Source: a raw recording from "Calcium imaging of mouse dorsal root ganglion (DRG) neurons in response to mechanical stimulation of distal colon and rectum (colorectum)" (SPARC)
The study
The authors image dorsal root ganglia (DRG, T12 to S1) of mice ex vivo, still connected to the colorectum, to find which neurons respond to mechanical (distension, mucosal shear) and chemical stimulation of the gut, and where they lie.

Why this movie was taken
It is one of many recordings across mice, ganglia and stimuli, not chosen for what it shows. This is the S1 ganglion of a female mouse, 15.5 weeks, saline group. The stimulus, read from the file name, is probably graded distension (steps from 15 to 60 mmHg); onset times are not recorded. VGLUT2 sensory neurons express GCaMP6f (brighter when calcium rises); only a small share of a ganglion's neurons serve the colon. Top panel: widefield fluorescence, reduced in size. Bottom panel: same field, aligned, each spot's rise over baseline relative to its surroundings (black none, white 5%), lightly smoothed; it hides whole-field changes, and movement, focus shifts or debris can light it up; rings or crescents are probably dust. 175 frames, 0 to about 35 s (about 0.2 s apart, timed from this mouse's other recordings), one in 12 kept, so brief events can be missed. Scale unknown.

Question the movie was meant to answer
Do any neurons in this ganglion change fluorescence during the recording, and if so which, when and for how long?

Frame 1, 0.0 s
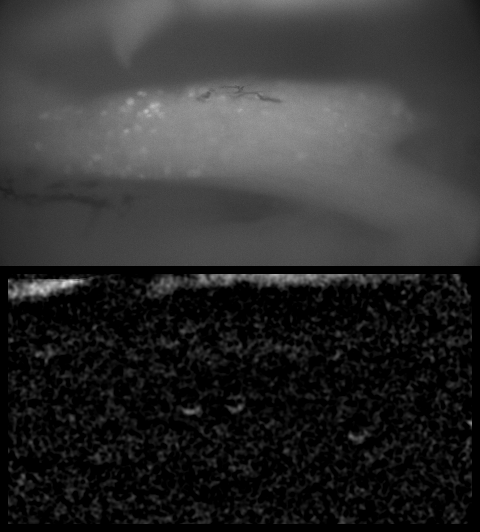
The S1 ganglion houses the cell bodies of sensory neurons whose single axon splits, one branch running to the periphery and the other to the spinal cord. In colonic afferents, stretch of the gut wall opens mechanically gated channels at the endings. If the depolarisation reaches threshold, spikes travel up the nerve and invade the soma, where voltage-gated channels admit calcium and GCaMP6f brightens. From other work, the indicator rises within tens to hundreds of milliseconds and decays over roughly a second, so a sustained signal would imply repeated firing. Graded distension, the probable stimulus, should separate low-threshold endings from those recruited only by noxious pressures. VGLUT2 labels many sensory classes, most serving targets other than the colon, so few responders are expected.

For now the ganglion looks quiet. Scattered somata stand out from its diffuse glow, most densely in a cluster near one end, but steady brightness may reflect strong expression, shallow position, or high resting calcium in stressed cells, and cannot be read as firing. No soma-shaped rise coincides with them in the change map: its crescents are probably dust, and the band along the field's edge lies outside the ganglion, probably from movement or uneven background there.

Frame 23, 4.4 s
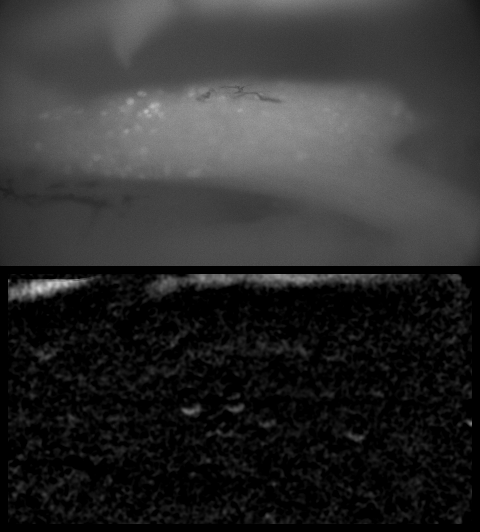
Almost all of the ganglion's neurons stay quiet through these 4.4 s, but one dim soma in the soma-rich end has probably begun to fire. It brightens from about 3.8 s and stands roughly 2.5% over its early level by 4.4 s, although the change map barely shows it yet. A climb lasting several frames in one soma suits a spike train loading it with calcium, and the tissue is essentially still, so displacement is a poor explanation. Silence elsewhere fits sensory somata, which rest well below threshold until spikes arrive. It may also mean that distension has not begun, or that few colonic neurons lie here: in an earlier study of this preparation, 91% of the colorectal neurons recorded were in L6 and only 8% in S1 (PMC6513768).

The crescents in the change map hold their place and shape, and fainter arcs beside them behave alike. A firing neuron should brighten as a rounded soma and then fade, so this steadiness strengthens the dust reading.

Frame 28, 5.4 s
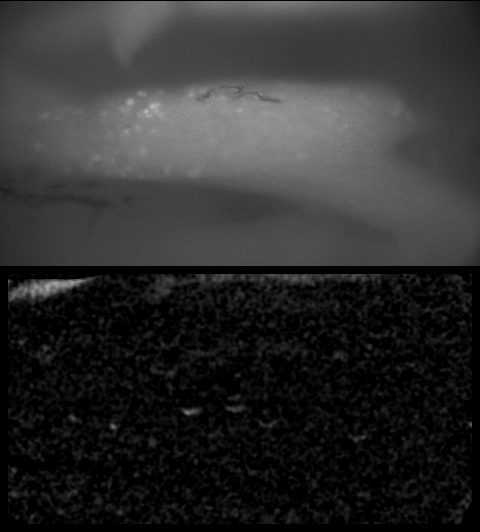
The neuron in the soma-rich end keeps loading with calcium and is now the ganglion's one convincing responder. In the raw fluorescence its soma climbs from about 2.5% at 4.4 s to nearly 4% over its early level at 5.4 s, a rise too slow for one spike, so repeated spikes are probably adding calcium faster than it is cleared. Most of this comes before the tissue moves at 5.4 s, with only this soma changing and no paired bright and dark edges around it, so displacement did not start it. The change map understates the rise, probably because the cell's reference level there is set too high. A weaker spot nearer the soma-rich tip has no clear rise in the raw fluorescence and is not good evidence of firing.

The rest of the ganglion stays quiet. The crescents thin out together with the band along the field's edge as the preparation begins to shift. This firing therefore began more than a second before the shift, and if the shift reports the gut being distended, the neuron was already active.

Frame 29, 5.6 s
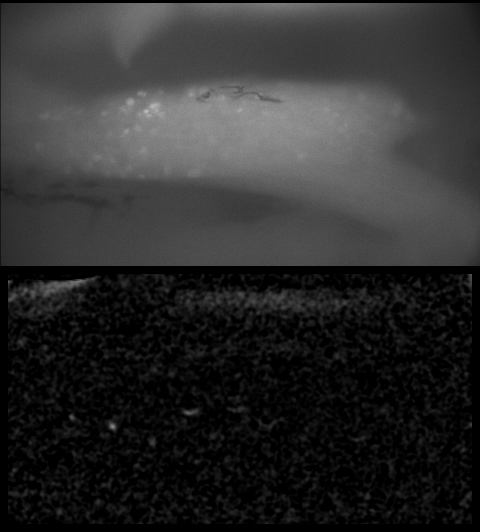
The neuron in the soma-rich end is probably firing repeatedly. Its soma stands about 5% over its early level at 5.6 s, compact and in place, after a climb that started near 3.8 s. That is slow for a single spike, so spikes are probably adding calcium faster than the soma clears it. The weaker spot nearer the tip does not grow, and a faint patch nearer the ganglion's margin remains too close to the flicker to count.

The preparation is now displaced, as the larger blank border left by alignment shows, and the crescents dim because dust stays with the optics while the tissue moves. Since the soma was brightening well before this, movement is not its main cause, though it may add a little to the last step. The shift might come from the colon being distended and tugging on the nerve, which is a guess; if so, this neuron fired before the stimulus and is not simply answering it. The dense cluster stays quiet.

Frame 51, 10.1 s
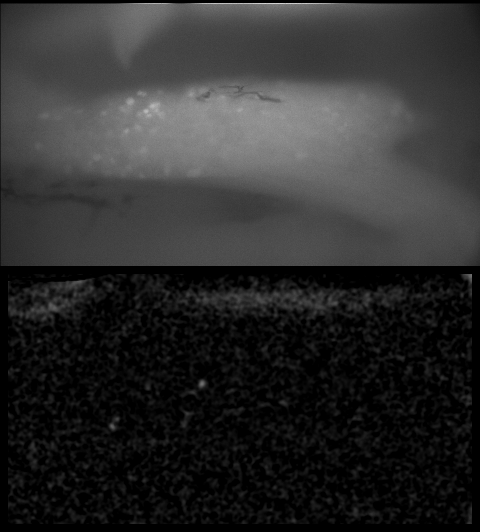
A second neuron has begun to respond, deeper inside the ganglion on the mid-ganglion side of the dense cluster. Its soma rises from about 6 s, reaches roughly 2.5% by 7.6 s and holds there to 10.1 s. The tissue has stayed displaced by a constant amount since 5.6 s, so a climb of nearly two seconds followed by a plateau reports calcium, probably from a sustained spike train, and not movement. A slowly adapting stretch afferent would behave this way if the displacement reflects distension, which is a guess.

A neuron at the edge of the dense cluster gives a brief transient, about 2% at 6.0 to 6.4 s and gone within a second, as a short volley would. Two weaker sites rise as the tissue is displaced: a patch beside the old crescent, which then declines, and a spot deeper in the ganglion. They may be adapting responses, but dust and camera structure lie close by.

The soma-rich neuron stays about 4 to 5% over its early level, so it is still firing. The weaker early spot vanishes by 6.4 s and was not a response.

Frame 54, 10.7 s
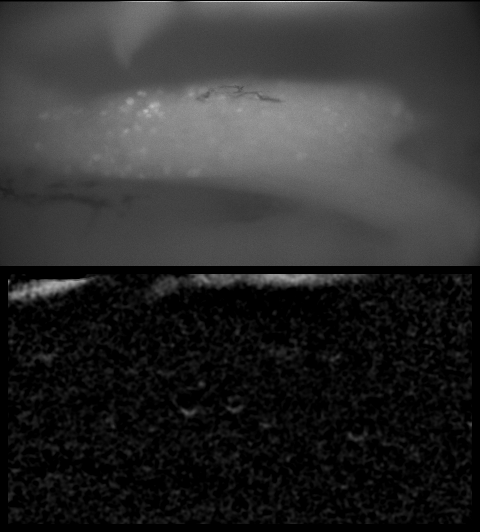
The mid-ganglion neuron's firing is probably slowing as the ganglion moves back toward its first position. Its signal holds to 10.3 s and then falls by about half by 10.7 s, a pace close to an exponential decay of 0.8 s. That is ordinary GCaMP6f decay once spikes stop, so calcium clearance through pumps and exchangers is enough to explain it.

The return at 10.5 s closes a displacement that lasted about five seconds, from 5.4 s. In this group's published protocol each distension step also lasts 5 s (PMC6513768), so the displacement is probably the pull of a distended colon on the nerve. The neuron's rise just after the pull and its decay on release would then be a response to the lowest pressure step. This is an inference, since no pressure trace is recorded.

The soma-rich neuron weakens in the change map but remains about 3 to 4% over its early level in the raw fluorescence, so it has not stopped. The two weak sites that rose with the displacement fade together on release, which either gut responses or optical artefact could produce.

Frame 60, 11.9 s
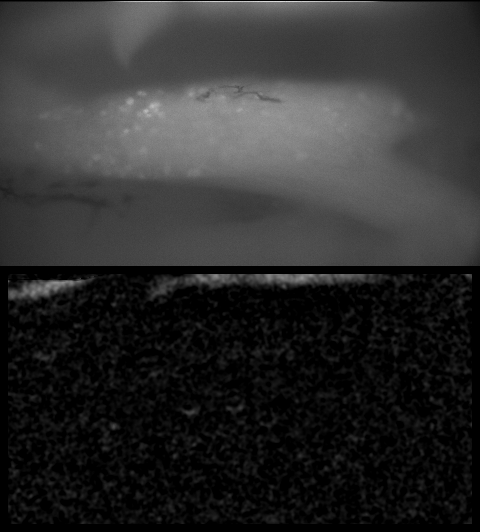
The mid-ganglion neuron completes its return to rest, fading smoothly from about 2% at 10.5 s to near baseline at 11.7 s, as calcium is cleared after its spikes stop. This decline continues after the ganglion has already moved back, so it follows the soma's own clearance and not the shift.

The neuron in the soma-rich end is still active. Its spot in the change map looks weak and intermittent, but the soma remains roughly 2.5 to 4% over its early level between 10.7 and 11.9 s. The tissue is then back near its starting position and the crescents are strong, so a displaced soma edge cannot account for it. Its fluctuations suggest irregular tonic firing. Because it began before the first displacement and continues after release, it does not behave like a simple stretch response.

The crescents begin to fade at 11.9 s as another displacement starts. The dense cluster remains quiet.

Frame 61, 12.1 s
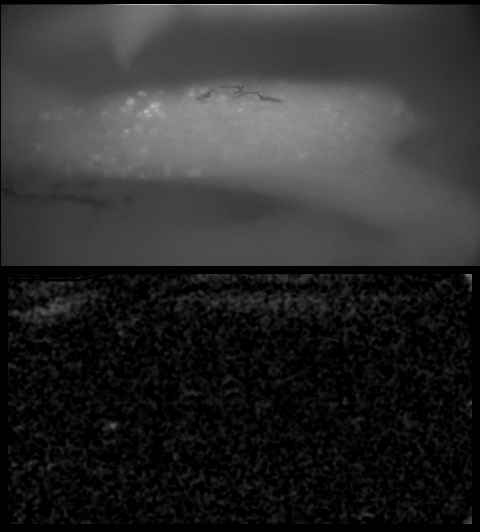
The ganglion is displaced again at 12.1 s, slightly farther than during the first episode. If these displacements report the colon being distended, this would be the next and higher pressure step, beginning about 6.5 s after the first; that remains an inference from the movement.

The neuron in the soma-rich end carries on much as before, about 3% over its early level, so its tonic firing does not depend on the tissue's position. Its spot grows slightly in the change map, which this shift could exaggerate.

The mid-ganglion neuron has only just begun to leave baseline and is not yet distinct from the flicker. During the first episode it also lagged the shift, as a soma accumulating calcium from a spike train should, whereas a displaced edge would change at once.

The dust reading is firmer: the crescents nearly vanish and faint arcs appear on the opposite side of their sites, as expected when fixed dust slides relative to aligned tissue. The dense cluster stays quiet.

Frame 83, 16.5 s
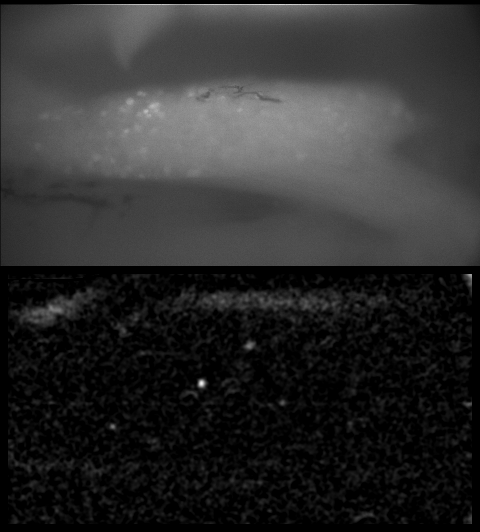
The mid-ganglion neuron responds again, and more strongly than before. Its soma climbs from about 1% at 12.1 s to more than 4% by 13.3 s and holds 4 to 5% through 16.5 s, while the tissue stays displaced by a constant amount. This plateau of about three seconds suits sustained firing that balances calcium entry against clearance. Its response to the larger displacement is nearly twice the first, as expected of a slowly adapting stretch afferent if the two displacements are rising distension steps.

A second cell, farther toward the opposite end and just inside the margin, fires two bursts, peaking near 13.1 and 15.5 s. Each decays within about a second, so it behaves intermittently under one steady displacement.

At 16.5 s a third neuron, at the margin by the dark strand, starts to brighten. The tissue has not moved since 12.1 s, so calcium entry is likelier than displacement. The soma-rich neuron is still 4 to 5% over its early level. A weak signal near the soma-rich tip, about 1%, accompanies this displacement and is uncertain.

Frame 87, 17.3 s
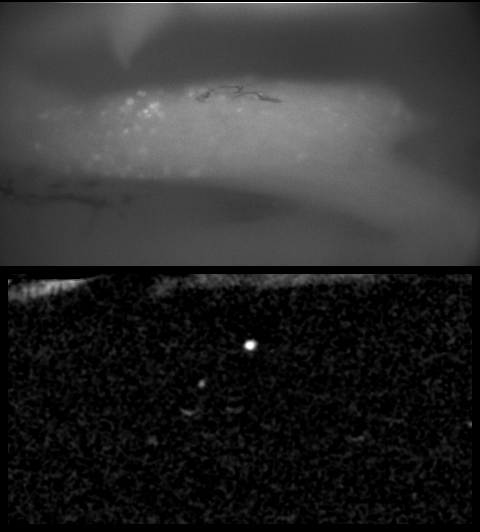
The neuron at the ganglion's margin, by the dark strand, is probably firing strongly. It climbs from about 2% at 16.5 s to 6% at 16.7 s and near 7% by 17.3 s in the raw fluorescence, beyond the change map's 5% ceiling. A rapid burst admitting calcium faster than the soma clears it would produce this. The steepest rise comes while the tissue is still, before the ganglion moves back from 16.9 s.

That return ends a second displacement of about five seconds. The mid-ganglion neuron leaves its plateau at the same time and falls from nearly 5% to 3% by 17.3 s, a decay of about 0.9 s that suits calcium clearance once spikes stop. Rising with one displacement and decaying on release, for the second time, makes it a good candidate for an afferent driven by distension.

The margin neuron does the opposite, starting late in the displacement and staying high through the release, so it does not follow the tissue's pull. The soma-rich neuron is lost in the change map by 17.1 s but is still about 3% over its early level.

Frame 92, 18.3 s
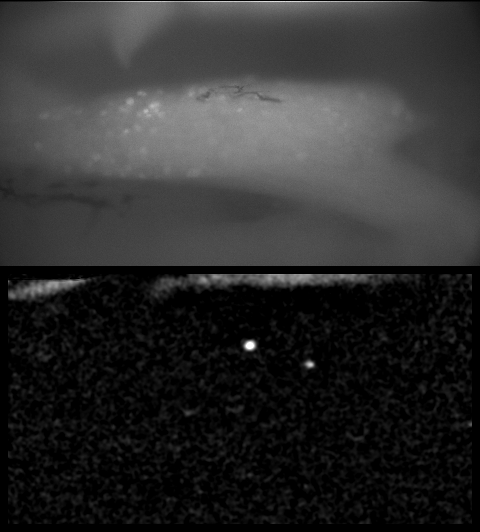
The neuron at the ganglion's margin is probably still firing: in the raw fluorescence it stays 7 to 9% over baseline through 18.3 s, with no decline hidden above the map's ceiling. One brief burst should have decayed by now, so continued spikes are probably replacing the calcium the soma clears.

The neuron farther toward the opposite end, just inside the same margin, fires another burst. It was near baseline at 17.7 s, is distinct at 18.1 s and is stronger at 18.3 s, in the place of its two earlier bursts. It emerges while the crescents hold nearly steady, which favours calcium entry.

Both cells are active while the ganglion lies near its starting position, between displacements. If the displacements mark distension, these neurons are firing with the pressure down, so recruitment by rising pressure is a poor explanation and spontaneous firing, or input from another target, is likelier. The mid-ganglion neuron instead fades to near baseline by 18.1 s after the release. The soma-rich neuron remains elevated, and the dense cluster stays quiet.

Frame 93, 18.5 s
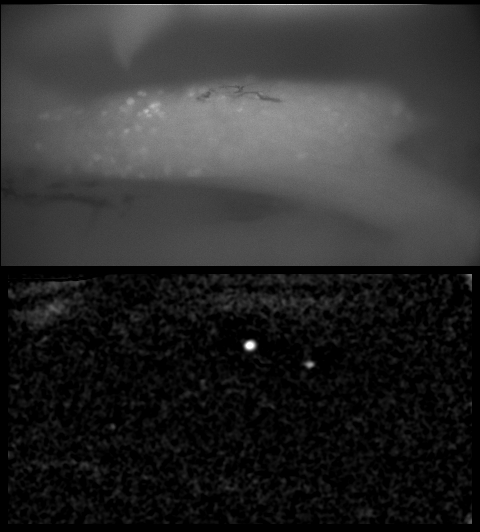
The neuron at the ganglion's margin keeps its high calcium signal through another abrupt shift of the preparation, which strengthens the case that it is firing. Between 18.3 and 18.5 s the raw field jumps, the band outside the ganglion largely fades and the faint arcs disappear, yet this soma's spot stays round, in place and near the map's ceiling. Sliding of the ganglion's edge should brighten a stretch of margin and change with each displacement, whereas continued spiking would keep a single soma loaded with calcium.

The neuron farther toward the opposite end also survives the shift, so its rise is probably real. It is slightly dimmer at 18.5 s, but one step coinciding with movement cannot show that its firing has slowed, and part of its gain at 18.3 s may have been movement too. No other neuron, including those in the dense cluster, rises clearly above the flicker.

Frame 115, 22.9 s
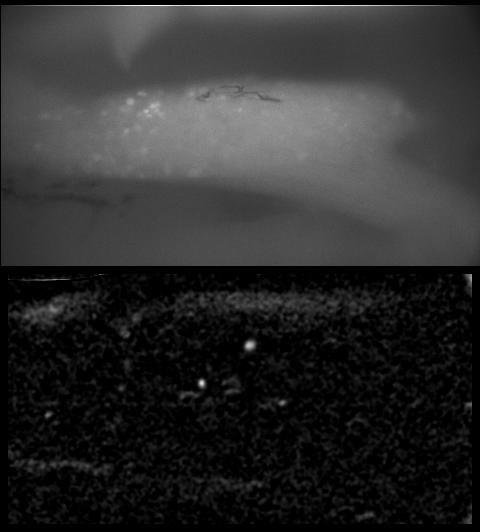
The neuron at the ganglion's margin has probably slowed its firing after about four and a half seconds. In the raw fluorescence it peaks near 9% at about 20.5 s, declines from 21 s and is down to about 4% by 22.9 s. The tissue is steady throughout, so calcium clearance explains the fade.

The mid-ganglion neuron responds to a third, larger displacement that began at 18.5 s. It climbs to over 4% by 20.1 s, dips near 21.3 s and recovers to over 4% by 22.9 s, as if its spike rate falls and rises within one step. A soma near the soma-rich tip rises more slowly, to about 2%, and a spot deeper in the ganglion holds 2 to 2.5%; both may be weak responses, although the latter adjoins an arc.

Other activity ignores the displacement. The neuron toward the opposite end bursts once, near 22.3 s. A dense-cluster neuron gives a brief 2% transient at 20.1 s, and its neighbour a weak rise from about 20.9 s. The soma-rich neuron continues 3 to 5% over its early level.

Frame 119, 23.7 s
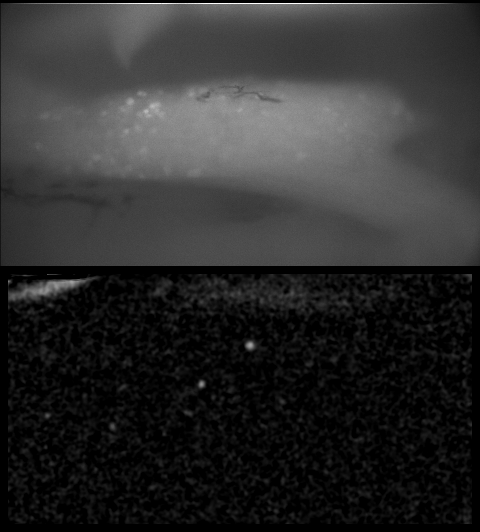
The mid-ganglion neuron's response to the third displacement is ending. Its soma, still strong at 23.3 s, dims at 23.5 s and clearly by 23.7 s, as the ganglion starts to move back after another displacement of about five seconds. The same order, tissue release and then a smooth fall in calcium, followed the first two displacements, so a stretch-driven spike train that stops on release remains the best explanation.

The soma near the soma-rich tip weakens at the same moment, and so does the faint spot beyond the mid-ganglion neuron. Both rose with the displacement, so they too may be stretch responses, although such weak signals could partly follow the movement itself.

The margin neuron fades on its own course, begun about two seconds before this release and much slower than the mid-ganglion neuron's. The soma-rich neuron, near the first candidate's place, is about 4% over its early level, continuing its tonic activity. In the dense cluster only a weak rise in one neuron persists.

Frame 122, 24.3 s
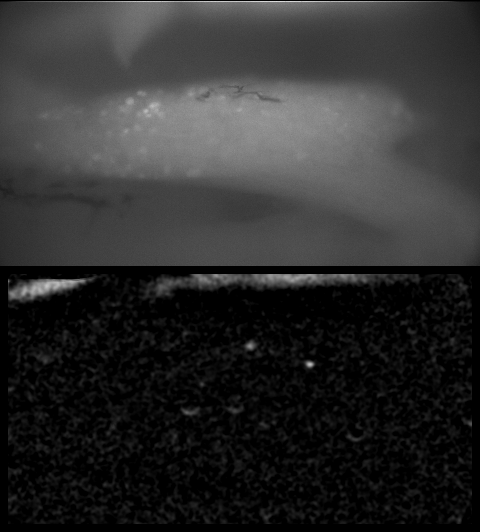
The neuron toward the opposite end, just inside the ganglion's margin, fires a fresh burst. Its soma is barely above the flicker at 23.7 s, distinct at 23.9 s, strong by 24.1 s and holding at 24.3 s, which suits spikes letting calcium in faster than it is cleared. The burst comes as the ganglion moves back toward its starting position. It has also burst under steady displacement and between displacements, so neither pull nor release seems necessary and it may be spontaneously active.

The mid-ganglion neuron shrinks to about 1 to 2% by 24.3 s, completing a decline of about a second that fits GCaMP6f decay after spiking stops on release. The margin neuron dims more slowly, with a decay nearer three seconds, perhaps because residual spikes still add calcium or because its long load is cleared slowly.

The soma-rich spot almost disappears from the change map, yet the soma is still about 3.5% over its early level with the tissue near its first position. It therefore keeps firing, and movement is not the explanation. The dense cluster shows no new response.

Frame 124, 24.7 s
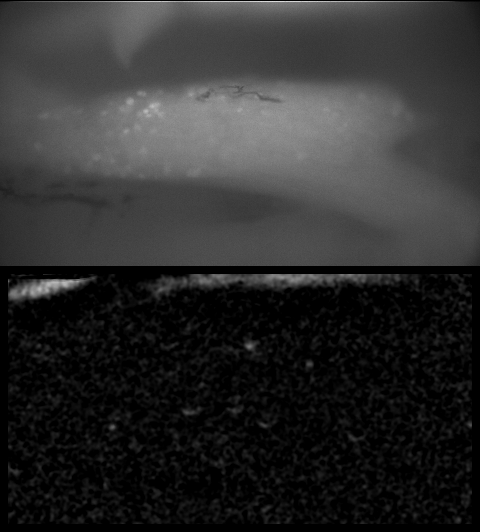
The neuron toward the opposite end is probably ending its burst and clearing calcium. Its signal drops clearly between 24.3 and 24.5 s while the crescents hold nearly steady, which favours firing over displacement. By 24.7 s only a faint, round remnant persists in place. The whole rise and fall takes about a second, as expected if a few spikes loaded the soma and its pumps and exchangers then removed the calcium. The last step is less secure, because most crescents and the outer band also weaken as the preparation shifts.

The margin neuron fades more slowly, suggesting that residual spikes still add some calcium, while the mid-ganglion neuron's remnant sinks into the flicker. In the soma-rich end, the compact spot is clearer at 24.7 s, but its soma has been 3 to 4% over its early level throughout, so the change is a small fluctuation in continuing activity. One arc deeper inside the ganglion strengthens, but its curved shape suggests dust. The dense cluster shows no new response.

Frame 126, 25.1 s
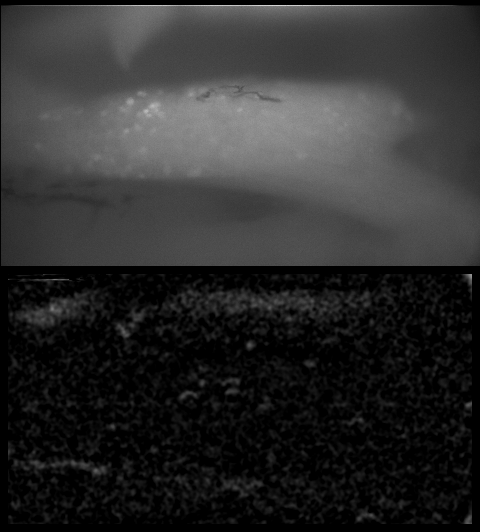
The ganglion is displaced a fourth time, farther than before, about 6.5 s after the previous onset. The regular spacing and stepwise growth fit a series of rising distension steps. In this group's protocol they run 15, 30, 45 and 60 mmHg, 5 s each (PMC6513768), so this is probably the highest pressure, although the movement is the only evidence.

The mid-ganglion neuron starts to brighten again among the arcs at 25.1 s. It is too faint to judge alone, but it has done the same after each earlier displacement. The neuron toward the opposite end keeps a faint remnant of its last burst.

The margin neuron continues its long decline and is about 2% over baseline. Four seconds is long for GCaMP6f decay alone, so a dwindling spike train or slow calcium clearance after a heavy load probably stretched it out. The soma-rich neuron is still about 3.5% over its early level. The outer tissue tip and dark strand light up because tissue has moved. The dense cluster stays quiet.

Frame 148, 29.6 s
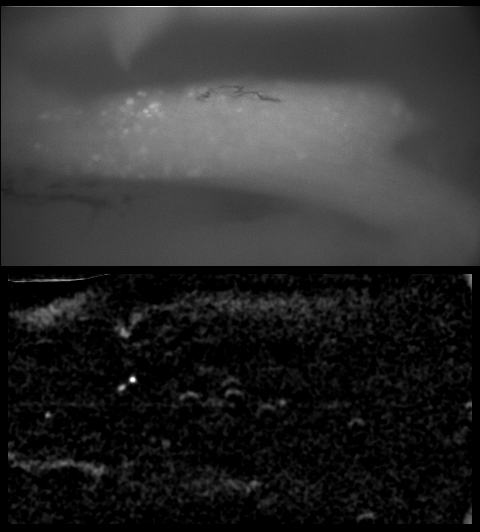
The mid-ganglion neuron responds to the fourth displacement but briefly: it peaks above 3% near 26 s and is almost back to baseline by 27.5 s, with the tissue still displaced. A spike train that adapts faster at this step would explain it. The soma near the soma-rich tip instead climbs to nearly 4% by about 27.8 s and holds near 3% at 29.6 s. This growth under constant displacement favours firing, and its response is larger than at earlier steps, as a pressure-graded afferent would show.

A dense-cluster neuron that gave brief transients earlier now fires harder, from 26.8 s, with peaks near 28.0 and 29.2 s, the second exceeding the map's ceiling. An adjacent soma joins from 29.0 s. Shared input or coupling is possible, but a guess.

The neuron toward the opposite end bursts near 25.6 and again near 28.4 s, which supports intermittent firing. The soma-rich neuron drops to about 1% over its early level after 27.5 s, ending more than 23 s of activity. The margin neuron reaches baseline near 28.6 s.

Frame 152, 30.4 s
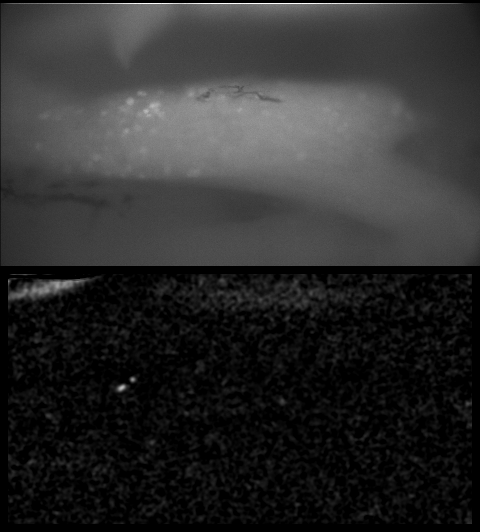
The two neighbouring neurons in the dense cluster probably both still carry a calcium load, but their activity is diverging. The first is past its peak by 29.6 s and falls to a moderate signal by 30.4 s, with a decay of about one second that suits clearance after its spikes slow or stop. Its neighbour strengthens to about 3% by 29.8 s and holds there, so continued spiking probably matches its clearance. These opposite courses weaken my suggestion of shared input or coupling. The neighbour's elongated signal could come from two overlapping somata.

The tissue moves back from about 30.0 s, ending the fourth displacement after five seconds. The soma near the soma-rich tip declines with it, over about a second, in a smooth fall that suits calcium clearance when a stretch stimulus is withdrawn; a contribution from movement cannot be excluded. The neighbour in the cluster ignores the release, so its firing probably does not depend on the pull. A faint spot near the first candidate's place is not convincing.

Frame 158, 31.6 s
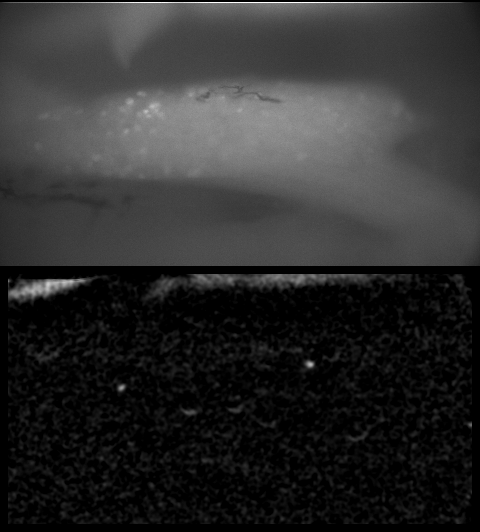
The neuron toward the opposite end, just inside the ganglion's margin, has fired again. Its soma is at baseline through 31.2 s, faint at 31.4 s and strong by 31.6 s, in what looks like the same place as its earlier bursts. The crescents, which returned from 30.6 s as the preparation moved back, are nearly steady over those last steps, so a quick volley of spikes admitting calcium explains the rise better than movement. It comes about three seconds after the previous burst and more than a second after the fourth displacement began to release. With its bursts falling both during and between displacements, spontaneous firing is likelier than a response to distension.

In the dense cluster, the first neuron is down to about 1% by 31.0 s and nearly gone by 31.6 s, which suits calcium clearance after spiking stops. Its neighbour still holds about 3%, so continued spikes probably keep it loaded after the tissue has moved back. This neighbour's signal also becomes rounder as the crescents return, which suggests that displacement caused part of its earlier elongation.

